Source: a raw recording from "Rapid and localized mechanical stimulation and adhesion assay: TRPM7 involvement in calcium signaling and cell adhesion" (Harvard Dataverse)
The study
The authors vibrate the soft gel beside a human umbilical vein endothelial cell (HUVEC) with a glass probe and follow intracellular calcium. One series varies the gel coating; another compares TRPM7 siRNA with non-targeting siRNA.

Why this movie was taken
It is one of many single-field recordings made to compare conditions, not chosen for what it shows. It belongs to the coating series: 20 kPa polyacrylamide with no crosslinker or fibronectin, no siRNA, 37 °C. Left: DIC. Right: the same field as the YPet/ECFP ratio of the Cameleon calcium sensor (higher means more calcium), log colour scale: blue 1.5 or less, cyan 2.0, green 2.7, yellow 3.7, red 5 or more. Brightness follows sensor fluorescence; colour in dim areas is unreliable. 40x widefield, about 0.4 µm per pixel (inferred). 27 unevenly spaced frames over 594 s: frames 1-5 are baseline, 30 s apart; the stimulus falls in the gap between frames 5 and 6 (120-231 s); then mostly about 10 s apart, and 30 s from frame 19. The probe was set about 6 µm from the cell edge, vibrated briefly at about 207 Hz and lifted; the vibration is not filmed and the probe's position is not logged. Fluorescence is smoothed and background-subtracted, without bleach or drift correction.

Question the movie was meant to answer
Does the calcium ratio of a cell on an uncoated gel change after the vibration, and if so when and where?

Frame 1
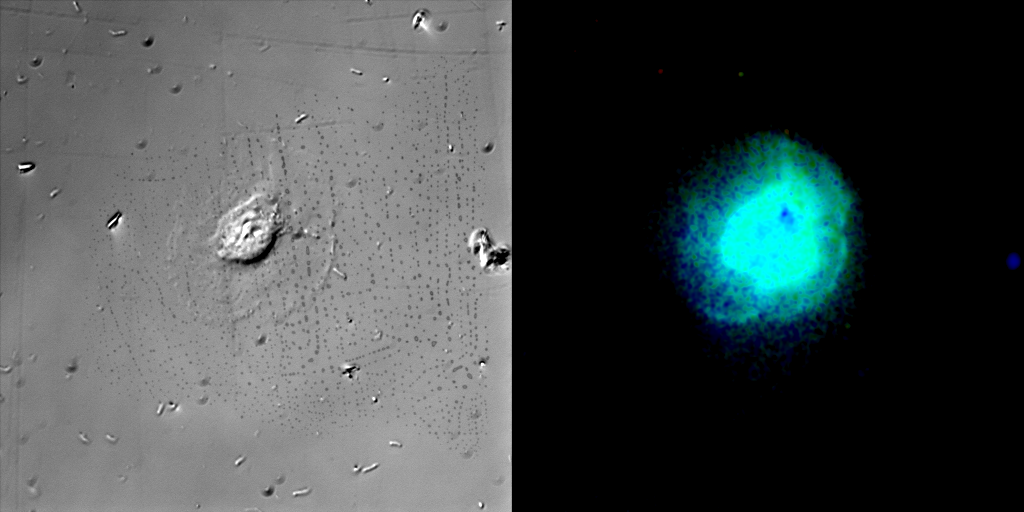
This is a single human endothelial cell with no neighbours touching it, so any calcium signal will have to come from the cell itself. At rest, calcium pumps in the plasma membrane and ER keep cytosolic calcium low. Opening channels in either membrane lets it rise, and calcium binding folds Cameleon so that ECFP passes more energy to YPet. Endothelial cells normally sense flow and stretch. Here the deforming gel would have to pull on the cell through its adhesions, and TRPM7 is the candidate entry channel in the wider study. Without crosslinked fibronectin, that link should be weak, so this condition asks how much response survives.

The cell has nevertheless attached and spread: DIC shows a thick, granular body surrounded by a thin, faintly outlined skirt, roughly 65 µm across. It probably holds on through proteins it secreted or that adsorbed from serum, though this movie cannot show that.

Before stimulation the cell looks quiet. The ratio sits near 2 throughout the thick body, with no hot spot or wave. One small patch at the rim of the thick body reads about 0.3 lower. Excluding sensor would dim both channels alike, so an autofluorescent organelle or an altered sensor environment is the likelier cause. The speckle in the thin skirt reflects sparse sensor signal, so it is not evidence of local calcium differences.

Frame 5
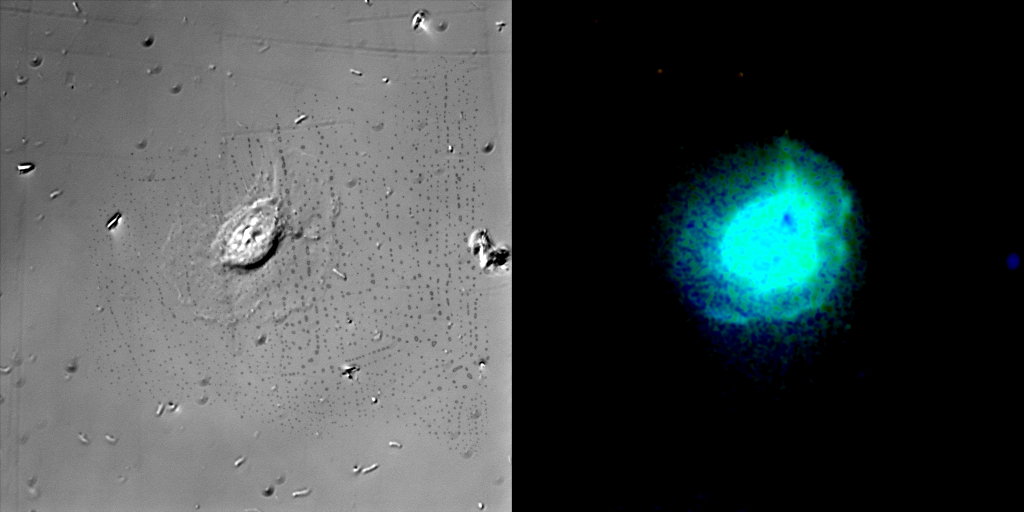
The cell keeps its calcium at rest while it starts to shift its body across its own footprint. Averaged over the thick body, the ratio stays between 2.02 and 2.06, no more than frame-to-frame noise. Pumping and leak therefore appear balanced, with no spontaneous transient caught, although 30 s sampling could miss a brief one. By the background's timing this is the last baseline frame, at 120 s, so the vibration has not yet come.

In these two minutes the body and its low-ratio patch move together by about 2 µm, while a gel-borne particle shifts far less. The thin skirt behind them draws in by roughly 5 µm, and the body begins to lose its roundness. Actomyosin pulling cytoplasm forward while the trailing skirt detaches would produce this. Because it precedes the stimulus, later movement in the same direction need not be a response.

Meanwhile, folds in the skirt beside the body bend, loop and break up, and a ridge along the margin ahead of the body sharpens. These are probably actin-driven membrane ruffles; the folded cytoplasm is thicker and so holds more sensor, which makes them brighter without a calcium rise. Later brightening there needs a ratio change to count as a response.

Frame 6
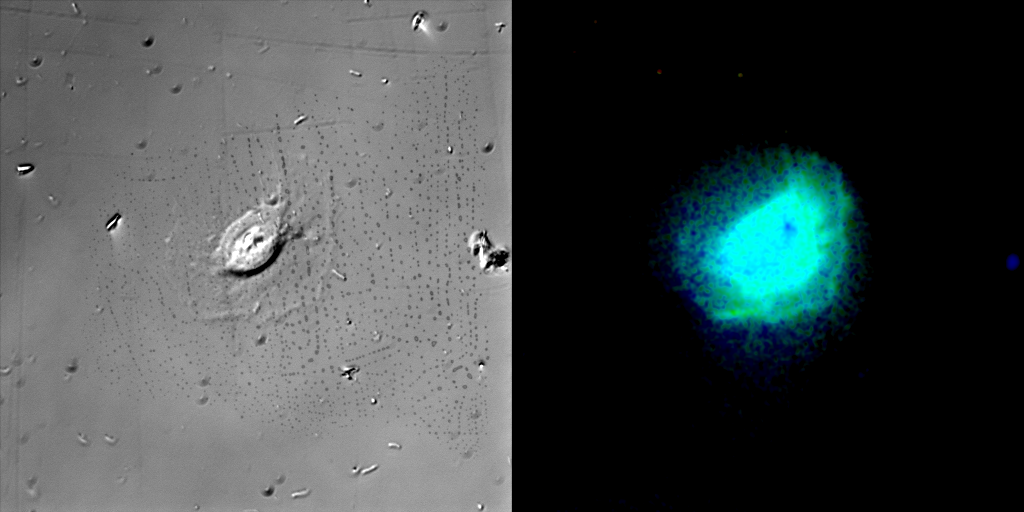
The cell shows no cell-wide calcium rise in this first frame after the vibration, but one part of its margin does. By the background's timing, 111 s separate these frames (120 to 231 s), and the thick body still reads near 2. Imaging resumed at once after the probe was lifted, and whole-cell responses in other recordings of this dataset are still plain in the first frames. A large response is therefore unlikely to have come and gone unseen, although the vibration's exact moment is unknown.

Along the ridge ahead of the body (the lower ridge) and the skirt just behind it, over about 20 µm, the ratio averages nearly 2.2, up from 1.9, with a local peak near 2.5. No other part of the cell falls to match, as it would if the whole cell had moved between channel exposures. This fits weak local entry. HUVECs on fibronectin gels can answer vibration with a rise confined to the side near the probe (PMC3203865), but the probe's position here is unknown. A spontaneous calcium flicker at an active margin, or a ruffle moving between exposures, could look the same.

The body has meanwhile advanced about 3 µm further toward that ridge, the skirt behind it has drawn in again, and sensor-rich cytoplasm is more elongated. This continues the baseline movement, perhaps somewhat faster, so it need not be a response.

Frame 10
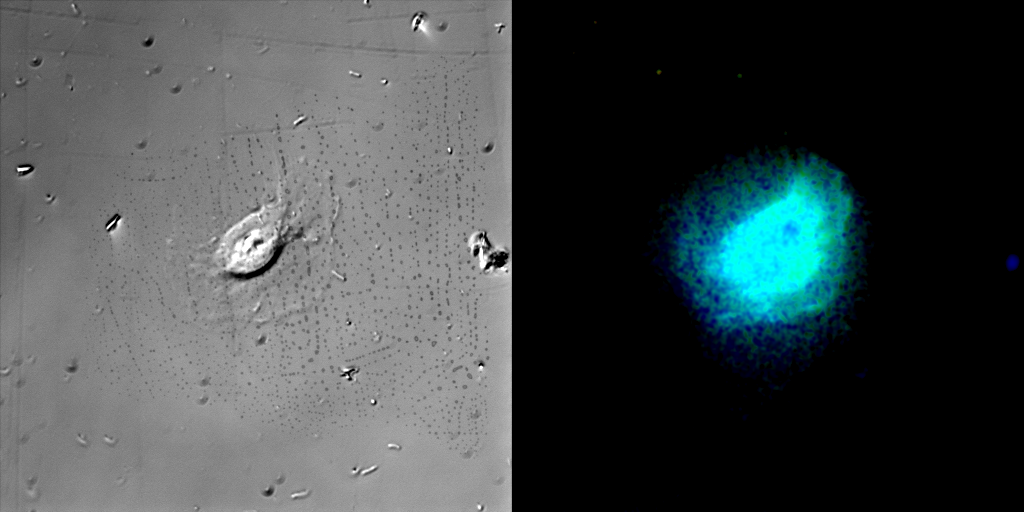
The cell holds its calcium at rest and shows no delayed, cell-wide response. By the background's spacing, these frames run to 264 s, 33 s after the first post-vibration frame, and the thick body stays near a ratio of 2 throughout, so there is neither a spreading wave nor continuing entry.

The raised ratio along the lower ridge is gone by the next frame, only about 4 s later, and does not return, although the ridge stays nearly as bright. Weaker elevation along the adjoining skirt fades with it. This could be the tail of a small peripheral calcium rise being pumped out; the thin margin has much membrane per volume, so it should clear quickly. Clear local responses in other cells of this dataset faded over tens of seconds, so this would have to be a much weaker one, nearly finished when imaging resumed. A spontaneous flicker or a moving ruffle also remains possible.

The margin keeps remodelling: the thin fold trailing from the body persists, and a curved fold sharpens along the nearby edge without a matching rise in ratio. Ruffling therefore continues at resting calcium, while the body itself advances by less than 1 µm.

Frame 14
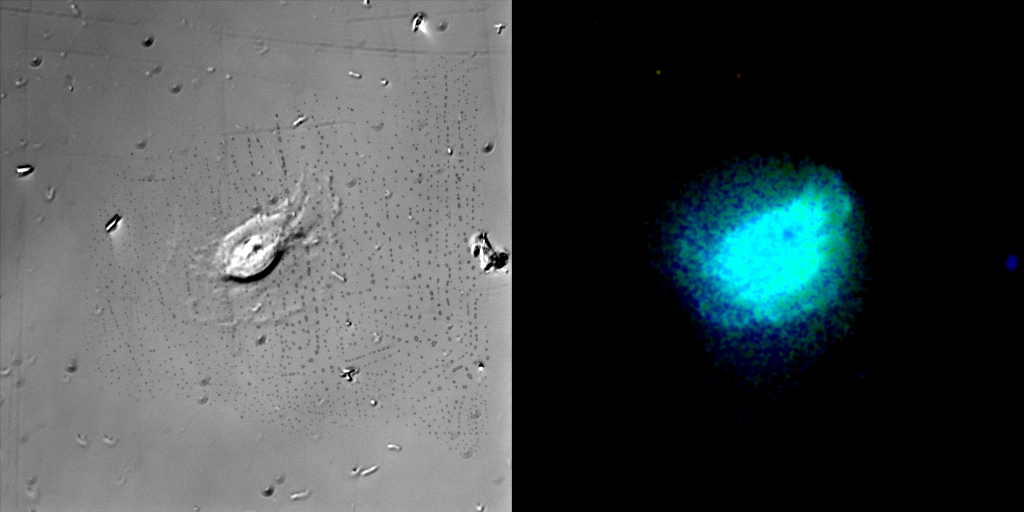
The cell still keeps its calcium at rest: the thick body stays between 2.00 and 2.03, within the usual flicker. By the background's spacing this is another 40 s, reaching 73 s after the first post-vibration frame. A delayed release from the ER large enough to fill the cell therefore becomes less likely. The lower ridge stays near the resting ratio and does not repeat its earlier rise.

The cell's shape changes more than its calcium. The fold rising from the body swings toward the nearby curved margin, and the narrow peak of sensor-rich cytoplasm broadens into a wedge on that side. The body and its low-ratio patch advance together by 1-2 µm toward the lower ridge, and faint straight streaks remain on the gel where the skirt has drawn back. These are probably retraction fibres, membrane still held at old attachment points, which would mean the cell does grip even this uncoated gel.

Actin-driven ruffling ahead, with actomyosin drawing the body forward, probably explains this. It happens without a detectable calcium rise, and its continuity with the baseline movement gives no reason to attribute it to the vibration.

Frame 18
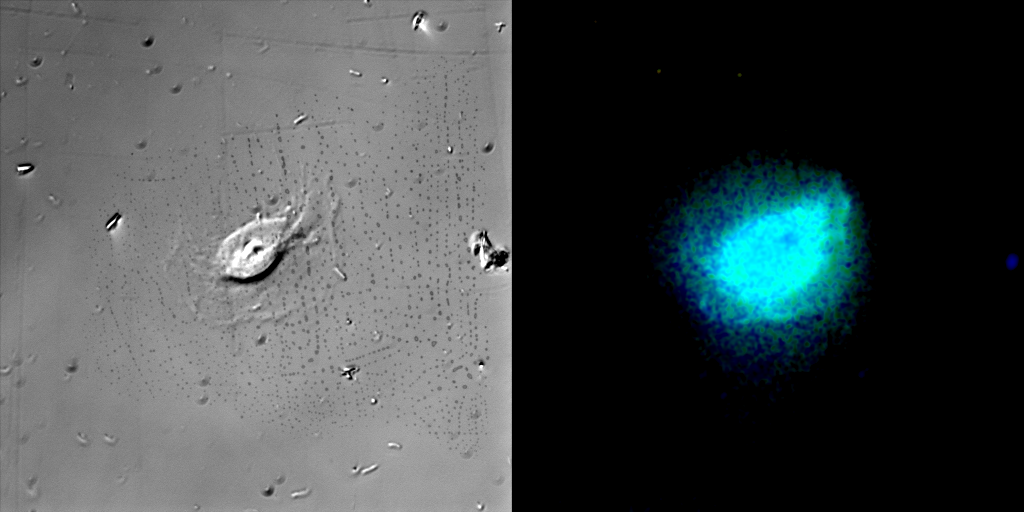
The cell still keeps its calcium at rest, now 113 s after the first post-vibration frame by the background's spacing. The thick body reads 2.00-2.03 in every frame, about 2% below its baseline. A difference that small is no sign of stronger calcium pumping, since noise or uncorrected sensor bleaching could produce it. With neither a delayed rise nor repeated spikes across samples 10 s apart, a slow ER-driven oscillation or sustained entry looks unlikely.

The margin remains active. The curved edge near the wedge of sensor-rich cytoplasm sharpens into a straighter, thicker fold, while the lower ridge brightens slightly and then fades. Both stay near the body's ratio, so they probably reflect ruffles gathering and releasing cytoplasm rather than local calcium entry. Ruffling alone thus does not usually raise the ratio here, which makes the lower ridge's single raised frame, early after the vibration, harder to dismiss as a ruffle, though one frame still cannot establish it.

The body keeps creeping toward the lower ridge, by another 1-2 µm, and lengthens slightly.

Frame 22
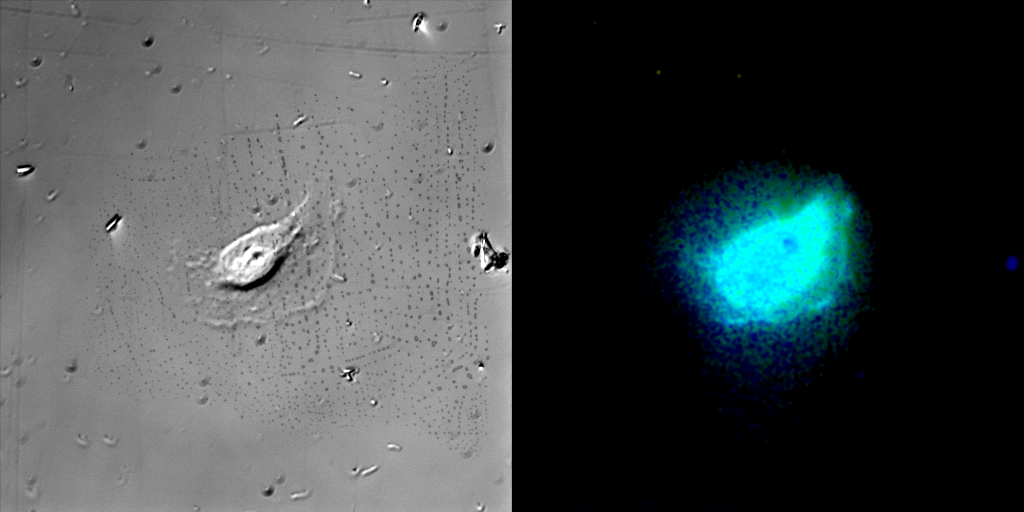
The cell still raises no cell-wide calcium signal, but it reshapes more abruptly than before. By the background's spacing this is about 100 s, reaching roughly three and a half minutes after the first post-vibration frame, and the thick body averages near a ratio of 2. In one frame its upper edge reads higher and its lower flank lower; by the next this has largely evened out. Calcium entry at one side would not lower the opposite side, so movement between the two channel exposures is the likelier cause, especially as the body outline changes in that same frame.

There, sensor-rich cytoplasm gathers into a sharper taper, continuous in DIC with a thin, pointed extension. Actomyosin contraction or local retraction could produce this, although a focus change may add to the sharpness. Ruffles brighten along the lower and side margins, then the straight side fold breaks up, all near resting ratio. Thirty-second sampling could now miss brief spikes.

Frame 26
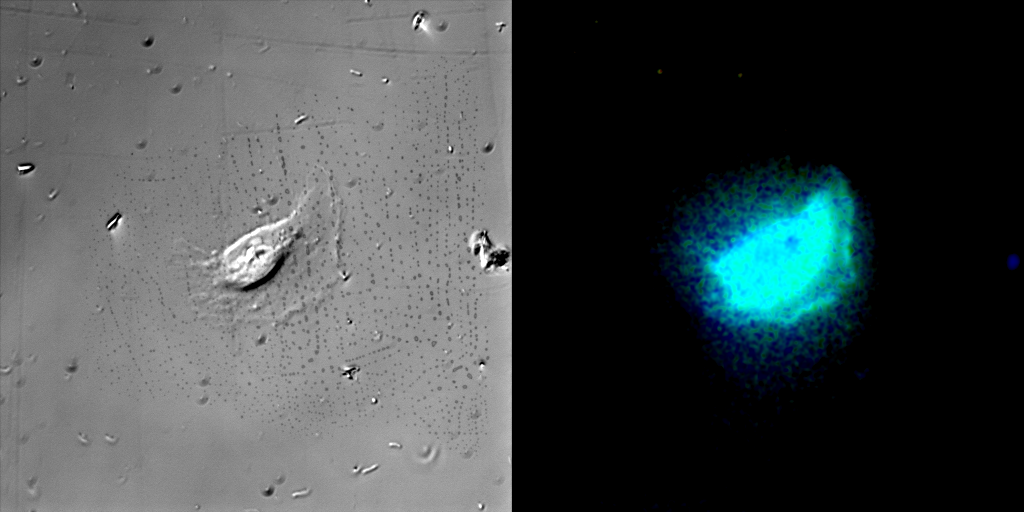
The cell keeps its cytosolic calcium at rest into the sixth minute after the first post-vibration frame, by the background's spacing. The thick body stays between 2.00 and 2.03 in every sample, with no wave, hot spot or renewed entry at the margin. Together with the earlier samples, this argues against a sustained or late response, but it cannot exclude a brief transient between these 30 s samples.

Its movement turns into retraction at one end. The body has nearly stopped advancing toward the lower ridge. Behind the end opposite the taper, the thin skirt instead draws back by 2-3 µm, and streaks radiate from that end onto the gel, probably retraction fibres at points still attached. Sensor-rich cytoplasm withdraws from part of the lower flank, leaving this end more pointed.

Elsewhere the straight side fold that broke up earlier gradually re-forms along the margin, and the lower ridge breaks into a wavier line. The thin extension fades in DIC while the taper stays, so a focus change may explain some of its sharpness. Actin ruffling at the active margins, with contraction behind, probably drives this remodelling; it needs no detectable change in bulk calcium.

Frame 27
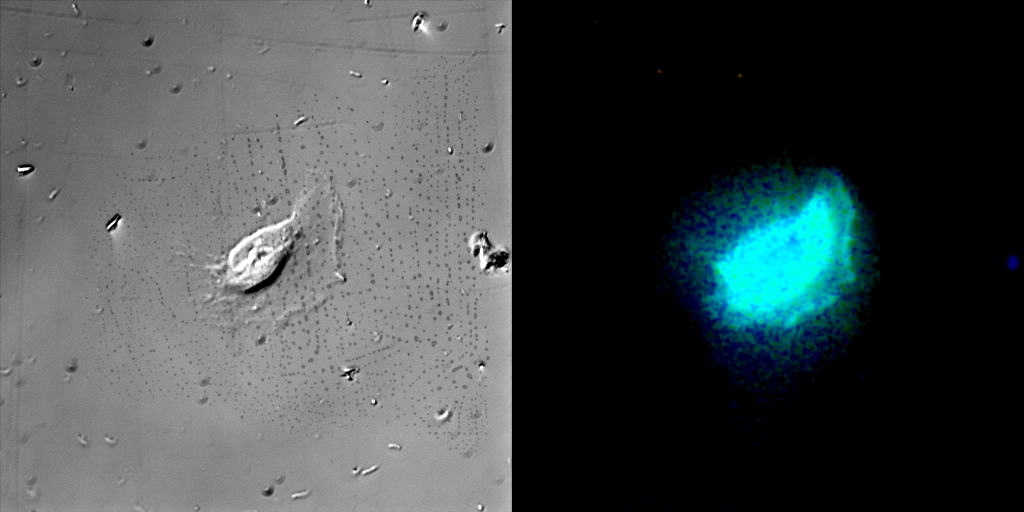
The cell ends the recording with its cytosolic calcium still at rest, about six minutes after the first post-vibration frame by the background's timing. The thick body remains near a ratio of 2, with no wave or local rise; the low-ratio patch persists.

The cell continues to retract from one end. The end of the sensor-rich body opposite the taper draws in by about 2.5 µm, and the thin skirt behind it by a similar amount. The body's centre and the patch shift only about 1 µm the same way, so whole-cell drift does not explain it. Fine streaks stay on the gel behind the withdrawing end, probably retraction fibres. The lower ridge becomes less distinct, and the fold beside the taper thickens at its lower end in DIC. Actomyosin contraction at the withdrawing end and actin ruffling on the other side are probable causes.

Overall, this cell shows no cell-wide, sustained or delayed calcium response, and its one brief peripheral elevation remains ambiguous. Weak coupling to uncoated gel could explain that, but so could insufficient gel deformation or an unresponsive cell. Another cell on uncoated gel in this dataset did respond throughout its body, so missing fibronectin alone does not guarantee silence.

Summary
At rest, this isolated endothelial cell balances calcium leak against pumping; entry or ER release that outpaced the pumps would fold Cameleon and raise its ratio. The vibrating gel would have to pull on the cell through its adhesions, probably weak on uncoated gel.

By the background's clock, the thick body stayed near a ratio of 2 through baseline (0-120 s), in the first post-vibration frame (231 s; label 114 s) and to the end (594 s). Only the lower ridge and adjoining skirt rose, over about 20 µm, averaging nearly 2.2 with a peak near 2.5, in that one frame.

The cell moved and reshaped far more. Its body crept about 10 µm across its own footprint, starting before the stimulus, while the skirt behind it drew in. The rounded body began to elongate late in baseline, was clearly longer after the gap, became wedge-shaped by about 304 s (label 297 s), sharpened at 384-414 s (labels 434-457 s) and ended nearly twice as long as wide. Actin ruffling and actomyosin contraction probably drove this, without needing a detectable change in bulk calcium.

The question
The movie answers mostly. It clearly shows no sustained, delayed or spreading calcium response: the body reads near 2 in frames 1-5, frame 6 (label 114 s) and all later frames, including labels 297, 480 and 594 s.

A large response hidden in the 120-231 s gap is unlikely. Imaging resumed at once after vibration. A fully coated cell recorded the same day stayed above a ratio of 4 for at least 25 s and took about a minute to recover, and a responding cell on uncoated gel was still near 4 in its first two frames.

A weak local response is not settled. The rise in frame 6 exceeds anything there in the other frames, and no other region falls to match. Yet it is gone 4 s later, in frame 7, whereas clear local responses in two sibling recordings faded over tens of seconds. The tail of a small entry, a spontaneous flicker or a ruffle moving between exposures would all fit. One of the two other uncoated cells compared responded throughout and one stayed silent, so this cell alone cannot show that missing fibronectin coupling explains its silence.

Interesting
1. The thick body and its low-ratio patch shift together by about 10 µm toward the lower ridge, at roughly 1 µm per minute, while a gel particle moves about 1 µm and that ridge roughly stays put. About 2 µm of this comes before the vibration. The cell is probably repositioning its nucleus and surrounding cytoplasm. The movement is clear; test its cause with a nuclear dye, gel beads and a myosin II inhibitor.

2. The cell polarises: its trailing skirt withdraws, leaving streaks on the gel, and late on (labels 480-594 s) the end opposite the taper retracts with streaks behind it. These look like retraction fibres, so the cell probably grips uncoated gel at some points. In migrating cells, brief local calcium pulses near the front regulate myosin (PMC4421034), so the frame 6 rise, on the side the body moves toward, could be one of these rather than a response. That is a guess; test with faster imaging, actin markers and unvibrated controls.

3. The patch keeps a low ratio throughout, though its contrast falls by almost half. Sensor exclusion alone should not lower a ratio, so autofluorescence or a local environment altering Cameleon is possible. Its persistence is clear, its cause unknown; test with organelle dyes, sensor-free cells and calcium calibration with ionophore.

